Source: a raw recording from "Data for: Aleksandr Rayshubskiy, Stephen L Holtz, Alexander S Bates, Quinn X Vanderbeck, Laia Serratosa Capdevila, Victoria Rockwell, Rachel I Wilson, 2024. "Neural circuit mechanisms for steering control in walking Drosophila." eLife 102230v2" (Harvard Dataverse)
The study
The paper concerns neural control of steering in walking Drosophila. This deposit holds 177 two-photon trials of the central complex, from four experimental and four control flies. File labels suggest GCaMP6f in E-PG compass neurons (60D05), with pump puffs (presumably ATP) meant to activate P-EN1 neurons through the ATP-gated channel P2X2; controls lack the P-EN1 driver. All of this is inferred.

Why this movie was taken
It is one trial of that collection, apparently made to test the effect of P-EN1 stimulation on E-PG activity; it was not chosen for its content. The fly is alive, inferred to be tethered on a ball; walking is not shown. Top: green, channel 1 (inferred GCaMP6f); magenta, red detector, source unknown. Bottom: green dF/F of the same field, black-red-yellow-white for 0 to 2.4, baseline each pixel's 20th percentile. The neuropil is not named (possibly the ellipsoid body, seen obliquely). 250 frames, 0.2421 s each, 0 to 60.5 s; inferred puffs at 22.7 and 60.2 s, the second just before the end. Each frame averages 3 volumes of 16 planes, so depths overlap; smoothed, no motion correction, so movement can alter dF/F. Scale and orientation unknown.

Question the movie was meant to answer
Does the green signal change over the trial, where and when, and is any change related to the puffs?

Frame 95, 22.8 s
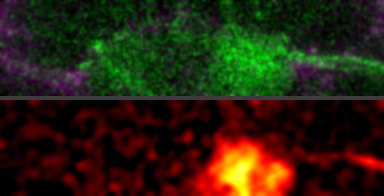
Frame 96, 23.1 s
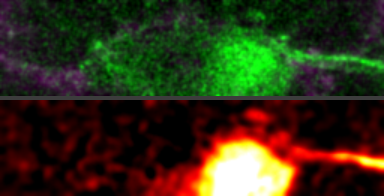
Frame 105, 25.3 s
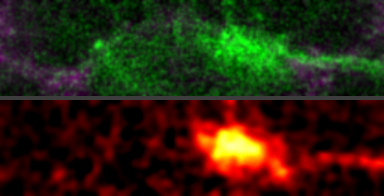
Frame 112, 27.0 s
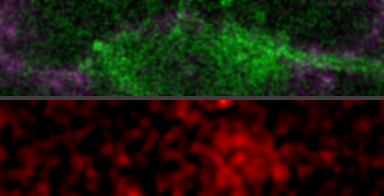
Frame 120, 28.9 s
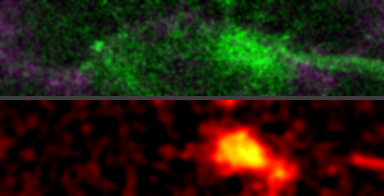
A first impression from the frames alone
Both inferred puffs ignite a quiet flank within one frame, in lower arbors that spontaneous bumps avoid. Seen: at 22.6 and 60.3 s the flank is at noise. One frame later it holds a large burst (off-scale by 23.1 s and at once at 60.5 s), with lateral-band calcium and no rise on the far flank. The other bumps (14.6, 29.4, 35.7, 42.0, 45.2 s) lie nearer the upper rim or crest. Established: P-EN activation can raise E-PG calcium. Inference: ATP-driven P-EN1 cells create a bump at a fixed place from a quiet visible state, rather than only moving an existing bump. The first burst is cut by the lower edge of the field, so its true centre may lie outside it.

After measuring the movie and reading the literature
Puffs make a compass bump at one place
In two flies whose turning neurons could be switched on by a chemical puff, all 16 puffs made a burst of activity at nearly the same place in the visible part of the brain's compass, including 7 given when no compass signal was visible, while 15 puffs in two control flies made no detectable burst.

What could not be tested comes first. Whether the puff created a bump or moved one that was faint or hidden needs the whole ring and the fly's walking; the lower ring is outside this field, so that claim stays open.

The fly's compass is a ring of E-PG neurons carrying a bump of activity that stands for heading. PEN1 neurons push it when the fly turns. Here PEN1 cells carry an ATP-gated channel and ATP is puffed on the protocerebral bridge (paper Methods).

The reader's observation holds for 2 of 2 puffs. The right flank is at baseline in frames 94 and 249 and bright one frame later (0.98 and 1.59 dF/F); the far flank stays flat. These are the largest onsets in the trial. Across two experimental flies 16 of 16 puffs beat every local rise in no-puff frames; in two control flies 0 of 15 beat the no-puff 95th percentile, 8 of those in a dim recording.

Could processing have made this? Averaging 3 volumes blurs onset to about 0.24 s; the first bright frame is not a latency. Averaging 16 planes overlaps depths, so 'lower' is a position in a projection, not a named arbor. The lower edge cuts the burst and pulls its centroid to a common height; green clips at the peak. None of these produces a puff-locked burst absent in controls.

Against the reading: 'avoided' lower arbors hold in trial 31 and weakly across fly17 (non-puff lower-box maximum 0.28-0.70 with the longer window), but fly22's few non-puff events are mostly low. The visible field was quiet before 7 of 15 rated puffs, yet 4 of those 7 had visible activity 1-3 s earlier, on the same flank for 22.7 s in this movie, and only 2 lacked a trace in both windows. When a bump stood on the left, signal ran along the lower edge after the puff, so a hidden sweep is plausible. Burst size did not depend on the earlier level in fly17 (rho 0.08, n=10), a weak null.

The source paper (PMC12279373) reports the main result: PEN1 puffs make the bump jump, rarely in controls, and the jump tends to land in one place. PMC5440168 shows P-EN activation exciting E-PG cells in isolated brains. What I did not find described is the puff given when no bump is visible; the paper discards faded-bump trials. The claim reaches four movies from two experimental flies and no further. The finding is real and expected; little is left as new.

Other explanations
1. A faint, recently faded or off-field bump was moved to the stimulated phase (about 75% for the quiet cases). For: recent traces in 4 of 7; with a left bump, signal appears along the lower edge in the frame after the puff (fly17 trial 9 at 13.1, 33.0 and 59.0 s; a check maps); a slight bottom-edge rise in frames 94 and 249 (0.49 and 0.71 against median 0.36), though the puff itself falls inside these frames. Against: 2 of 7 show no trace; in the main movie the first bright frame is already on the flank.
2. Coincidence with a spontaneous bump (<1%): 16 of 16 exceed the no-puff maximum.
3. Movement, clipping, pressure or projection artefact (<2%): shifts at most 0.3 px in the main movie; fly22 has larger ones (up to 5.7 px), so its pattern outside puffs is less secure. Controls show no burst; the far flank is flat.
4. ATP acting without the PEN1 driver (<3%): 0 of 15 control puffs; the paper's own control.
5. Lower arbors are a special site that natural bumps avoid (about 5%): fly22 contradicts it; fly17 may simply not have held that heading. Not tested: natural occupancy over all fly17 trials.

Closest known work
PMC12279373 (source; passages opened) is nearest. Same: flies, puff-locked jump, fixed landing place, control. Different: it analyses visible, stable bumps and discards faded ones. Left as new: only the puffs given when no bump is visible (7 of 15 rated), with cause unsettled.
PMC5440168 (passages opened; Turner-Evans 2017): optogenetic P-EN activation reliably evokes E-PG calcium, imaged in the gall of ex vivo brains. It makes excitation without a heading bump expected; no bump position in a living fly.
PMC10881393 (passages opened): stimulates FC2, not PEN1.
Green et al. 2019 (not in the open collection; not read): by the source's account PEN1 stimulation makes the bump jump and the fly turn back.
Kim et al. 2017 (recalled, not opened): optogenetic placement of an E-PG bump; a lead only.

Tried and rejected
Quiet start against latency and peak: no detectable effect in fly17 (n=10), a small sample with clipped peaks. Lateral bands as a readout of a bump below the field: they mainly follow the right flank (r 0.78, 0.26, 0.89) and barely the left, so this failed. 'Avoided lower arbors': rerun with longer windows; the earlier values of 1.05 and 0.84 in fly17 trials 9 and 22 partly reflect the shorter window, so I softened that objection; the fly22 contradiction stays but rests on 9 frames. Residual-bump search before puffs: no sector above z 2.4 at once before 7 quiet puffs, but recent traces in 4; z values are the maximum over 12 sectors, so about 3 is weak evidence. The 'quiet' label is relative to each trial. The rise null in a check was contaminated by frames just before puffs; replaced by a check. Two recalled paper ids failed.

